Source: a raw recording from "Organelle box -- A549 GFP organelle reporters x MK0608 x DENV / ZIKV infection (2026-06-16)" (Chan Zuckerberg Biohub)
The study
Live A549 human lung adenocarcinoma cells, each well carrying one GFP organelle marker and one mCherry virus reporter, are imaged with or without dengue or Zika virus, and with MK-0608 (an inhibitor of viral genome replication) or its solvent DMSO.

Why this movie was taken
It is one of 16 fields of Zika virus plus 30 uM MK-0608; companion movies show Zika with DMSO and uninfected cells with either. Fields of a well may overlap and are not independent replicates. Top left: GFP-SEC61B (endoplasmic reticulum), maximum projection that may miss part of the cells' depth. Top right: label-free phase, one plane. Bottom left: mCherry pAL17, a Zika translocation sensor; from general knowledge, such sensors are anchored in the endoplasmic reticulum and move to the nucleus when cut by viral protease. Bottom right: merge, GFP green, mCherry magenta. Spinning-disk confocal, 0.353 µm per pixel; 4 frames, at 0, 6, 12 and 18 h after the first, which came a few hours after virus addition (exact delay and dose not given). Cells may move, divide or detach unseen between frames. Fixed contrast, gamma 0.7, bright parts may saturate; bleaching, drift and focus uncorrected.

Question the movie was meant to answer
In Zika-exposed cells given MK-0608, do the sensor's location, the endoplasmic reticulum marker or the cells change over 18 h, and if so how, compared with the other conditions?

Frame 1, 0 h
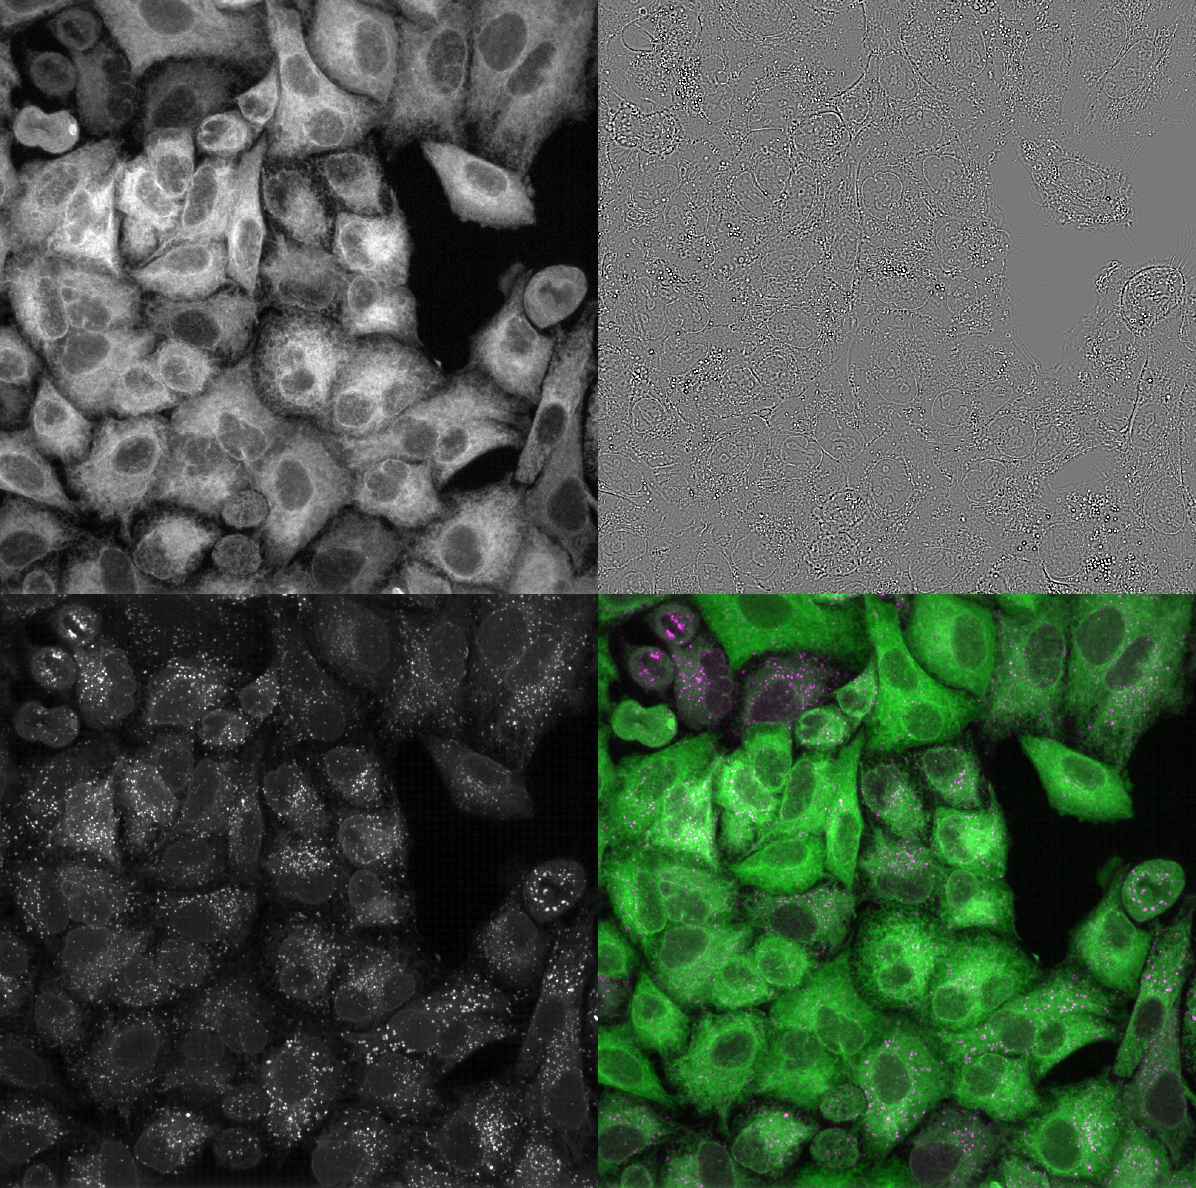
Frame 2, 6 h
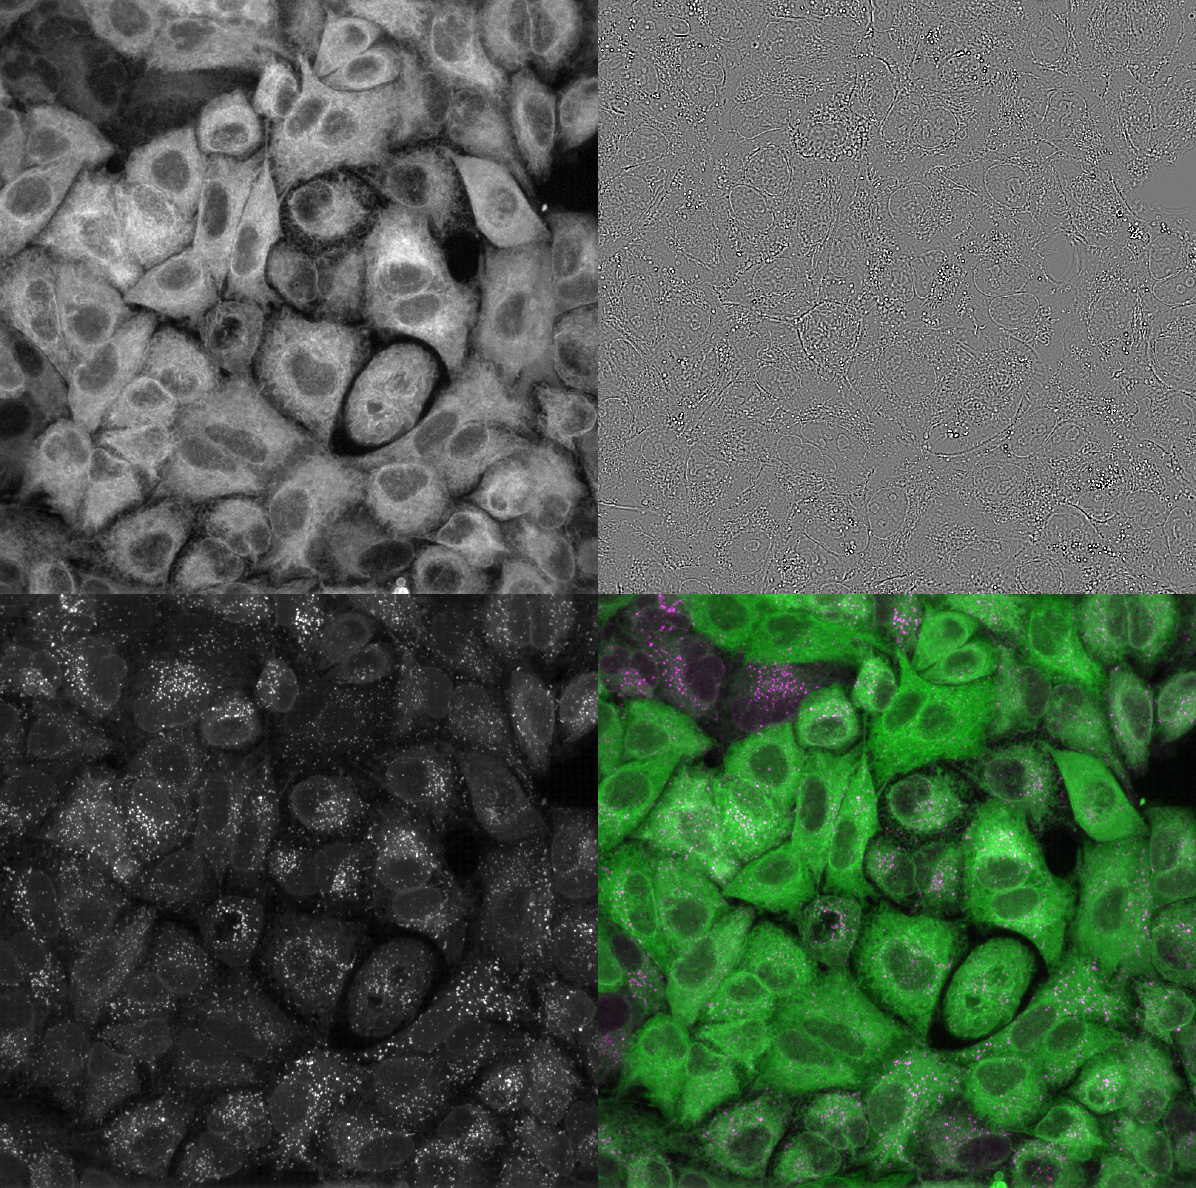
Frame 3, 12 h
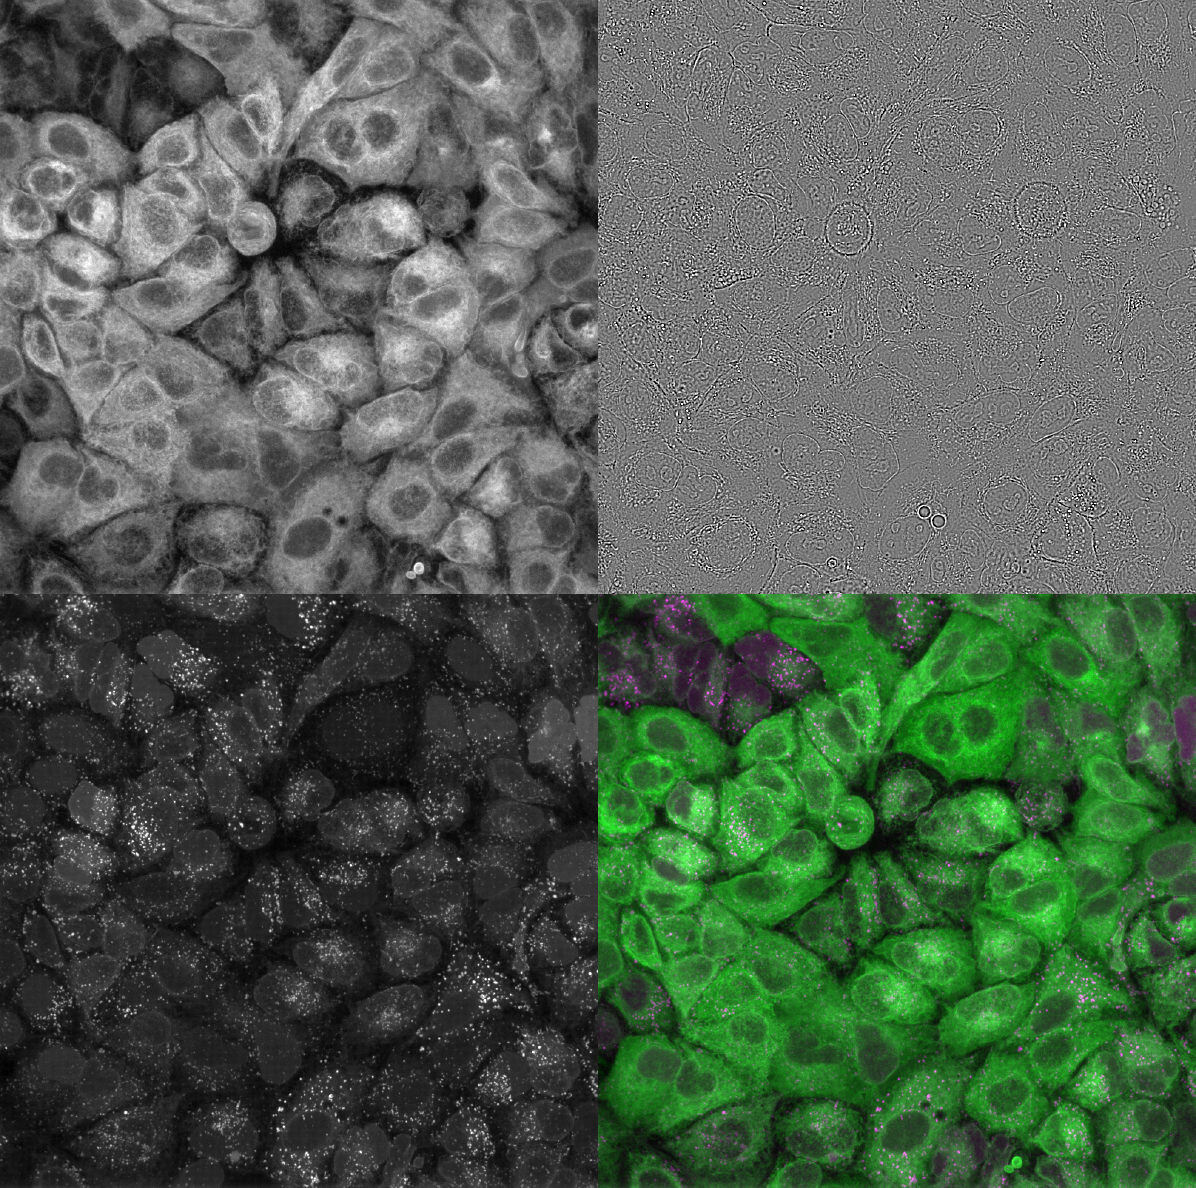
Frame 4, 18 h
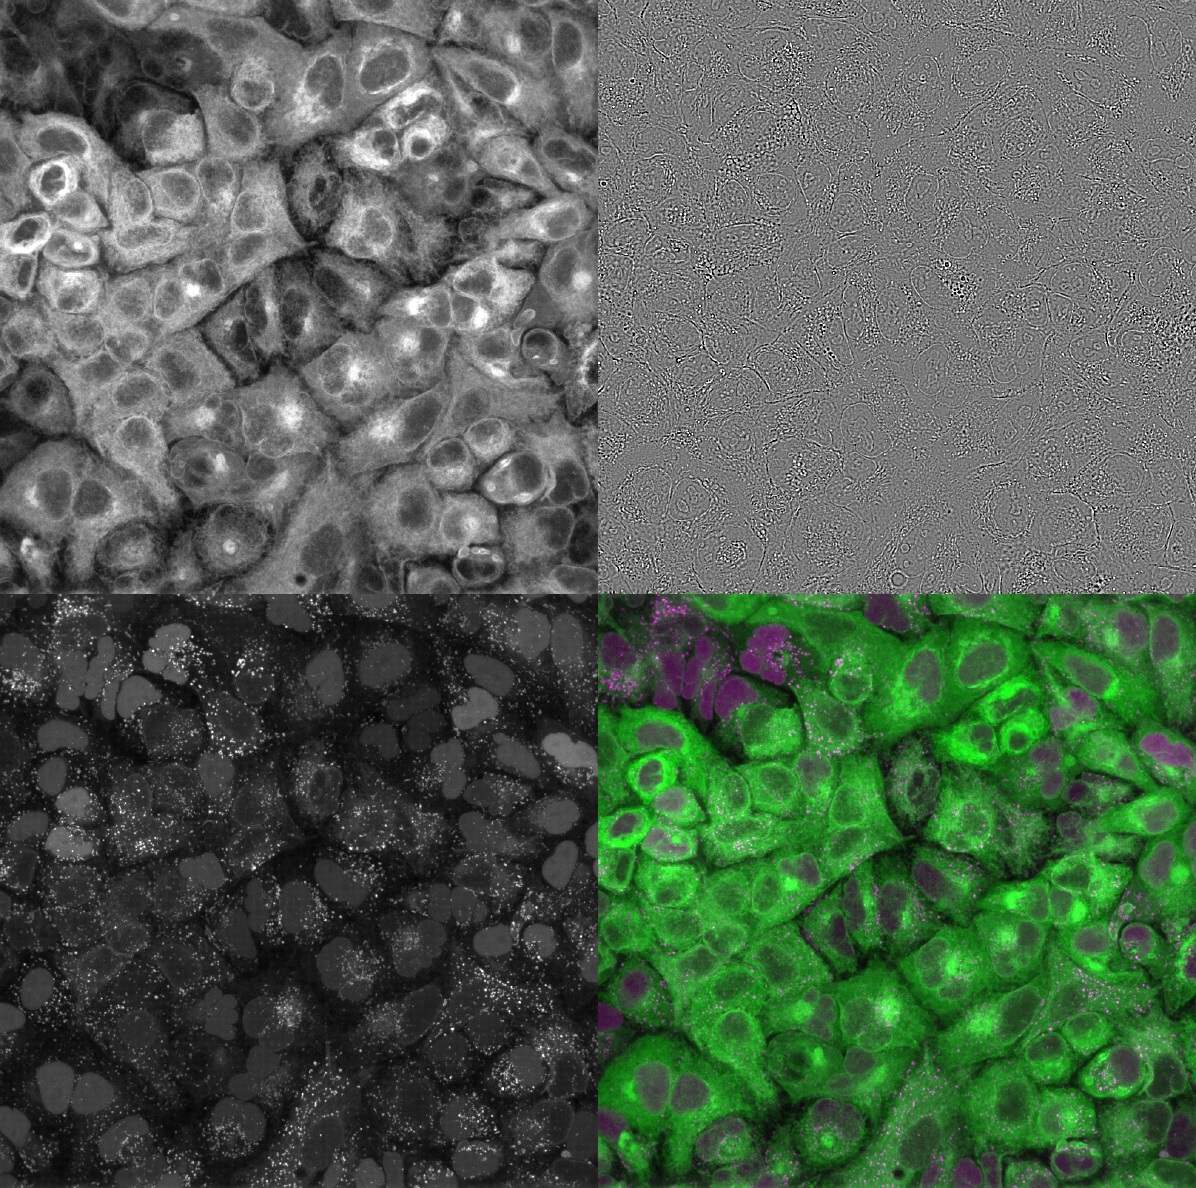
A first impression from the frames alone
Endoplasmic reticulum masses and sensor cleavage separate in both directions. Seen: some cells have a dense SEC61B mass beside a nucleus with little mCherry, while the corner cells have bright nuclei and no obvious mass. Known: protease and replication membranes both arise at the endoplasmic reticulum. Inference: remodelling and detectable cleavage may have different thresholds, or MK-0608 may partly uncouple viral protein build-up from RNA synthesis. Weak sensor expression in the first group and weak SEC61B in the second are simpler explanations.

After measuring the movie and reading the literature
Membrane clumps and virus sensor only loosely match
In one field of Zika-exposed cells given a replication blocker, 13 of 18 dim nuclei in cells with clumped membranes were still enriched for the virus sensor, and at least 15 other nuclei were enriched without a clear clump, so the two signs match loosely; low sensor level and infection stage are likely but untested reasons.

First, what is missing: sensor signal was not normalised to each cell's total, there is no viral-protein stain, and there is one well per condition. Cause is therefore untested.

The first reader saw cells at 18 h with a dense endoplasmic reticulum (ER) mass and a dim nucleus, and a corner group with bright nuclei and no obvious mass. Both appearances are present. Dim, however, is usually not unmoved. Of 18 dim nuclei in mass cells, 13 had nuclear mCherry more than 2.3 times the surrounding level; 5 did not. Over all 31 mass nuclei the count is 26. That cut is imperfect, since some uninfected nuclei reach it under overlying puncta, and a stricter difference limit excludes most dim nuclei. Low sensor is a plausible reason: of 10 nuclei with very little mCherry in two other infected movies, 5 had ER compactness above the control limit.

The other direction stands: 15 of 41 nuclei outside the corner, classed as having no mass, were enriched. In the corner SEC61B was low from the first frame, so it was not lost during filming. One corner cell has a small mass at higher gain. Low marker alone is not enough, because low-SEC61B cells in DMSO can show strong masses. Stage may explain it; one binucleate cell gained nuclear signal before its masses.

The two readouts correlate in this movie (rho 0.42, n=72) and, by a difference measure, in two sister fields (0.32-0.34), but not significantly in the DMSO field. Strict two-by-two tests are not significant, uninfected fields show a similar correlation, and among mass nuclei the more compact have dimmer nuclei (rho -0.57). So the readouts are loosely linked at best, and the first reader's separation is not ruled out. Mismatch in both directions also occurs with DMSO, so it does not require the drug.

One lead remains: at matched nuclear signal, compactness was lower in three MK-0608 fields (1.99-2.35) than in one DMSO field (3.42 at 12 h, 2.98 at 18 h). Slower infection, background haze and well differences could produce this.

Maximum projection and saturation could produce some bright centres, but not readily the bright nuclei.

The record has no analysis. The nearest opened paper already reports nuclear release correlating with perinuclear ER signal in dengue-infected cells; another shows Zika proteins without the polymerase NS5 clustering ER. The drug comparison was not found in the searches made, which does not show it is unpublished. Most likely reporter dose and stage; not proven.

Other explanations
1. MK-0608 partly uncouples viral protein from ER remodelling (about 15%). For: with N-C 0.07-0.13, median score is 1.99 (n=23), 2.35 (12), 2.06 (18) in D4_10, D4_7, D4_2, against 3.42 (13) at 12 h and 2.98 (10) at 18 h in C4_7; p<=0.008 against 12 h. With N/C 2.3-8 the medians are 2.04, 2.38, 2.43 against 2.95 and 3.06. Against: one well per condition, one DMSO field, non-independent cells; D4_10 has a higher fluorescence floor (1st percentile 26 against 0 in C4_7 at 18 h), which lowers contrast; released sensor may accumulate in slower infection; mismatch also occurs without drug.
2. Independent within-cell thresholds without a drug effect (about 10%). For: both mismatch classes exist. Against: 6 h gaps; order followed by eye in only one cell.
3. Weak sensor or weak SEC61B alone (about 10%). Explains low-sensor mass cells; not the enriched cells with normal SEC61B and no mass.
4. Thickness, crowding or rounding read as masses (about 5%). Diffuse bright centres occur at 12 h after probable division; uninfected scores exceed 2.51 in 3 of 87 nuclei. Does not readily explain compact blobs in DMSO.
5. Division or focus: possible for AQ, 1 cell; not a general explanation.

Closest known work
Nearest, opened: PMC9640912, FlavER, an ER-anchored, protease-released nuclear reporter with an ER lumen marker in dengue-infected U2OS cells. Same: nuclear and perinuclear ER signals followed in single cells; strong positive correlation reported (text and Fig. 8B caption, n=14 infected). Differs: dengue, U2OS, ER intensity rather than compact masses, no polymerase inhibitor in the passages read.
PMC10754076 (opened): Zika concentrates ER into perinuclear main compartments; cells with main compartments, several clusters or normal ER are described; compartments and viral RNA rise together from 16 h; NS1-4B without NS5 induces ER clustering. Differs: HeLa, RR-mNeonGreen, no cleavage sensor.
PMC4862633 (opened): 7-deaza-2'-C-methyladenosine (MK-0608, identity from general knowledge) inhibits Zika RNA and antigen in Vero cells; added later than about 10 h it gradually loses activity. No ER imaging.
PMC7708840, PMC6508626, PMC11578589: search openings only, not opened.
Left as new: only the per-cell comparison of compact SEC61B masses with sensor release for Zika with and without MK-0608, as an unreplicated lead.

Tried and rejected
Not run: total-sensor normalisation per segmented cell, the exact fraction of control nuclei above N/C 2.3, blind mass scoring, a second DMSO-infected field (opening limit; folder other8 has unconfirmed identity and was not used). 
Rejected: automatic nuclear segmentation; automatic corner scores (neighbour contamination); N/C limit 3.66 (inflated by puncta in controls). The strict mass limit 2.51 flags only 4 of 72 nuclei outside the corner although 31 were classed as masses by eye, so main-movie threshold counts are insensitive. A looser limit, 2.1, gives 9 both, 12 mass-only, 21 translocation-only, 30 neither, but flags 8 of 87 uninfected nuclei. 
Processing: maximum projection can overlay thick perinuclear ER into bright centres and mix cytoplasm over nuclei; projection of mCherry is not stated. Gamma, 8-bit steps and saturation (main and C4_7 reach 255 at the 99.9th percentile at 18 h) affect scores. Six-hour sampling hides order.

